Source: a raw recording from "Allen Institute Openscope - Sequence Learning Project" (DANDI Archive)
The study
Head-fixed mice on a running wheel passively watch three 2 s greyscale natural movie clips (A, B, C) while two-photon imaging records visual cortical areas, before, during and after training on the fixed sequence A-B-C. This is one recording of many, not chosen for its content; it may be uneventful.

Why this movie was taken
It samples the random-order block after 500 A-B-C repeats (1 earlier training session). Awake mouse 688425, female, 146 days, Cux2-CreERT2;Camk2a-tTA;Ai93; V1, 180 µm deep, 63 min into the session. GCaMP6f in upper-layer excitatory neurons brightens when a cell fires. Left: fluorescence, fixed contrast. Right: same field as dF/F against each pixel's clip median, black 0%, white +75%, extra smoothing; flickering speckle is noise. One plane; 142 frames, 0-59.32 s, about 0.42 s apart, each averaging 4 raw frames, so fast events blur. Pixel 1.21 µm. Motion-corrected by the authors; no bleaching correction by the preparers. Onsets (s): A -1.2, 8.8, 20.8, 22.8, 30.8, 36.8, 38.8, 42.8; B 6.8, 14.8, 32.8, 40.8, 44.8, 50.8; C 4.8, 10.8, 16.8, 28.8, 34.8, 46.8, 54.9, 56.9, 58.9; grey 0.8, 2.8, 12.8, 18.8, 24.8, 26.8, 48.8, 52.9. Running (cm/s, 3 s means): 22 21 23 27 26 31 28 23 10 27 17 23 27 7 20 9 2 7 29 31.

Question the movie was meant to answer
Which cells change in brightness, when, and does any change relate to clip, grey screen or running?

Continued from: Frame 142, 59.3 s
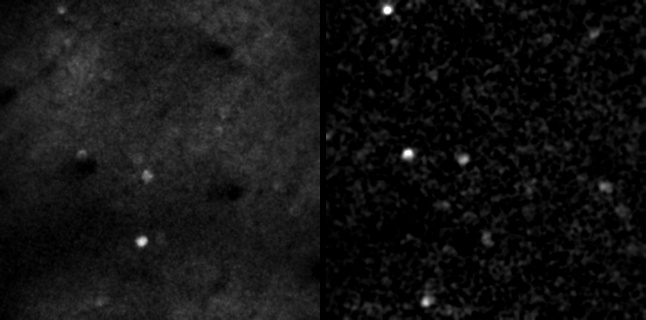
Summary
Upper-layer V1 excitatory neurons fire sparsely and briefly here. Calcium enters during spiking, GCaMP6f brightens, and most transients last one to three frames, so activity passes between small groups.

- Clip C: a neuron just above the dimmer soma fired 0.3-0.7 s into all nine Cs (weakly at 47.5 s) and at no other time. A vessel-side neuron fired strongly at the end of five Cs (18.9, 30.7, 37.0, 56.8, 58.9 s), but also at a B-to-grey change (53.0 s).
- Clip B: a lower-corner neuron fired at 7.6, 15.6, 33.7, 45.4 and 51.7 s, 0.6-0.9 s into B; its upper partner joined the first four. Neither responded to the B at 40.8 s. A third upper cell rose in all six Bs, weakly in that one.
- Clip A: a corner neuron fired in the later part of five of eight As (strongest at 0.4, 24.4, 38.3 and 40.4 s), weakly in two and not in the last.
- Grey: quieter. The brightest soma was the exception, surging by 2.5, 13.9, 19.8 and 26.1 s, and climbing from 50.5 s late in a grey to peak 0.5 s into B. It stayed quiet in the grey from 52.9 s.

Diffuse signal, probably neuropil, was on average higher in B and C than in A or grey.

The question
The movie answers it largely yes for clip, only partly for grey and running. Small sets of neurons brighten at fixed moments of a clip, in random order. The best evidence is the early-C neuron (nine of nine) and the B cells (five, four and six of six). A recording of the same field three days later, with another order, shows the same positions active again: the lower-corner cell in all eight Bs and the C neuron in all eight Cs that began in it. Late-A firing is weaker evidence. Clips B and C had about three clearly active cells per frame, A about half that and grey fewer than one. Running is neither necessary nor sufficient: the B pair fired at mean speeds near 31 and 9 cm/s, and the number of active cells did not rise with speed. A gain effect cannot be excluded with 3 s averages.

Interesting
1. B cells and the trained transition. After A, the trained order, the pair fired in two of three showings (33.7 and 45.4 s). After C or grey, the lower-corner cell fired in all three, its partner in two. Expected B input is thus not clearly suppressed, and another study of layer 2/3 in mouse V1 found no significant prediction error after substituted sequence elements (PMC10849505). The miss at 40.8 s may be chance or slow running. Compare many A-B and other-to-B trials, matched for running, before and after training.

2. The brightest soma's slow surges. They last for seconds, extend into probable dendrites, and rose in five of six grey stretches, usually after about a second. In the later recording of this field they rose in six of seven grey stretches, but sometimes outside grey too. Delayed grey drive followed by adaptation is plausible; ongoing bursting and slow decay from high indicator expression are not excluded. Confidence in the grey link is moderate, in the mechanism low. Vary grey duration and record its spikes electrically.

3. Diffuse signal. Its drop by 38.7 s, despite mean running of 27 cm/s, suggests clip-dependent population input. The field moved by no more than about 0.3 µm and the dimmer soma kept its brightness, which makes a large focal shift unlikely, but it also edged up during a still grey period. Confidence is moderate. Image a calcium-insensitive fluorophore alongside, with pupil tracking.

